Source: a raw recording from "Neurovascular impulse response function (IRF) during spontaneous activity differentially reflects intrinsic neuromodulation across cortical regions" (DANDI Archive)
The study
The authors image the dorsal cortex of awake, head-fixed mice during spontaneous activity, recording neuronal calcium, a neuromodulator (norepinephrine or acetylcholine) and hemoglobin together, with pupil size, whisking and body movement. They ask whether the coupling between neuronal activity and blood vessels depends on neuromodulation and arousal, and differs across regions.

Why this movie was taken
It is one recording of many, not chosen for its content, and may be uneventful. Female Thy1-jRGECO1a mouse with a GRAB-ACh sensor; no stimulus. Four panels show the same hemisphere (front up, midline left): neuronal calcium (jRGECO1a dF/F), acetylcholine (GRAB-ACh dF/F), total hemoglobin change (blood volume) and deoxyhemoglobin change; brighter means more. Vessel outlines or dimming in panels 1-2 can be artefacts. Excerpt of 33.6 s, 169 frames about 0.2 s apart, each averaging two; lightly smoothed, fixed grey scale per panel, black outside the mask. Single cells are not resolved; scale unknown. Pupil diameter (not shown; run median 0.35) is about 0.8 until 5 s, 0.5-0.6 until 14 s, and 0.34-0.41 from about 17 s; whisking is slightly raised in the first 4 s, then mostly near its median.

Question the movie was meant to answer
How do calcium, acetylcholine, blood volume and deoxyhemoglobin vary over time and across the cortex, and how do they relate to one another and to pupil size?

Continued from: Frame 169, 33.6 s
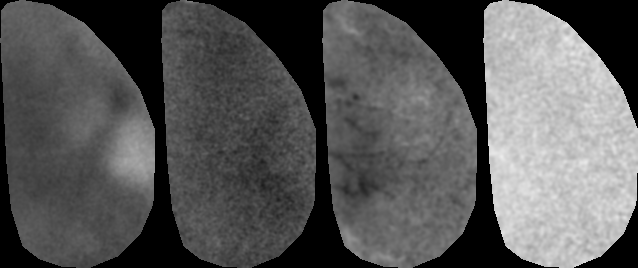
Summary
Excitatory neurons fire in regional bursts, arterioles probably dilate or constrict over them, and blood flow sets how much deoxyhemoglobin washes out through veins converging on the midline. Acetylcholine from the basal forebrain overlies this as arousal drifts. With a wide pupil, acetylcholine surged broadly at 0.4-0.6 and 1.6-1.8 s. Blood filled the cortex by 1.0 s, then drained by 4.2 s with little local match to firing. Another acetylcholine surge at 7.8 s accompanied broad filling, peaking near 8.2-8.4 s and reversing by 10.4 s. As the pupil narrowed, mean calcium fell and bursts grew larger and more regional. Blood filled lateral cortex by 11.4 s, vessels over anterolateral neurons at 15.0-15.8 s, posteromedial cortex at 18.0 s, lateral cortex at 22.0 s and the hemisphere, lateral cortex most, at 27.0 s. Deoxyhemoglobin fell around or after each, weakly after 27.0 s, yet other bursts brought little blood. Widespread neuronal silences, probably down states, came at 22.0, 31.6 and 33.4 s and ended abruptly. A brief acetylcholine volley occurred at 32.8 s despite the small pupil.

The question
Partly. Calcium varies fastest and most regionally. Once hemisphere-wide changes are removed, blood volume follows calcium with a lag of about 1.0-1.2 s (correlation 0.5 overall, 0.6 at 14-23 s), but little filling followed bursts at 19.6, 23.0 (lateral) or 24.8 s, so coupling varies. A large part of the early changes is instead cortex-wide; in other work such a component tracks pupil size (PMC4922613). Deoxyhemoglobin often falls during or after filling (8.4, 17.2, 23.0 s), yet can rise with volume (5.0, 15.8 s). Acetylcholine is broader; its largest surge came with a wide pupil (1.8 s), and its level was low at 15.8 and 33.6 s, but the volleys at 7.8 and 32.8 s show that pupil size does not predict each one. Hemisphere-wide acetylcholine runs opposite to deoxyhemoglobin (correlation -0.6), and vessel traces are always opposite in the two, so hemoglobin crosstalk is real there. Locally it matches calcium in the same frame; in another mouse of this study, with a several-fold larger acetylcholine signal, it does not, which favours calcium crosstalk for the small patches here. One pass from wide to small pupil and no noradrenaline signal also prevent causal conclusions.

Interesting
1. Similar bursts get different blood responses: anterolateral vessels engorged after the 14.6 s burst but barely filled after 24.8 s, and posteromedial cortex filled after 17.2 s but not after an equal burst at 19.0 s. Noradrenergic constriction or recent vessel history could gate coupling. I am fairly sure of the contrast, unsure of the cause. Test with burst-triggered averages, a noradrenaline sensor and adrenergic blockade.

2. Much of the hemisphere falls silent, then rebounds within about 0.2 s (22.2-22.4, 33.4-33.6 s). This could be down states, or drowsiness intruding on wakefulness. I am confident of the calcium pattern, moderately of the interpretation. Test with local field potential, EEG and muscle recordings.

3. A small posteromedial site repeatedly empties ahead of its surroundings, from 9.0 to 11.6 s, near 15.2 s and from 20.6 s on, without a matching deoxyhemoglobin drop. It appears in another run of the same mouse too, so it is probably a fixed feature, such as a superficial vessel that constricts or is compressed easily, and not an after-effect of the 18.0 s dilation. Recurrence is certain; the vessel type is not, and vessel motion could contribute. Test with two-photon vessel diameter and red-cell velocity.

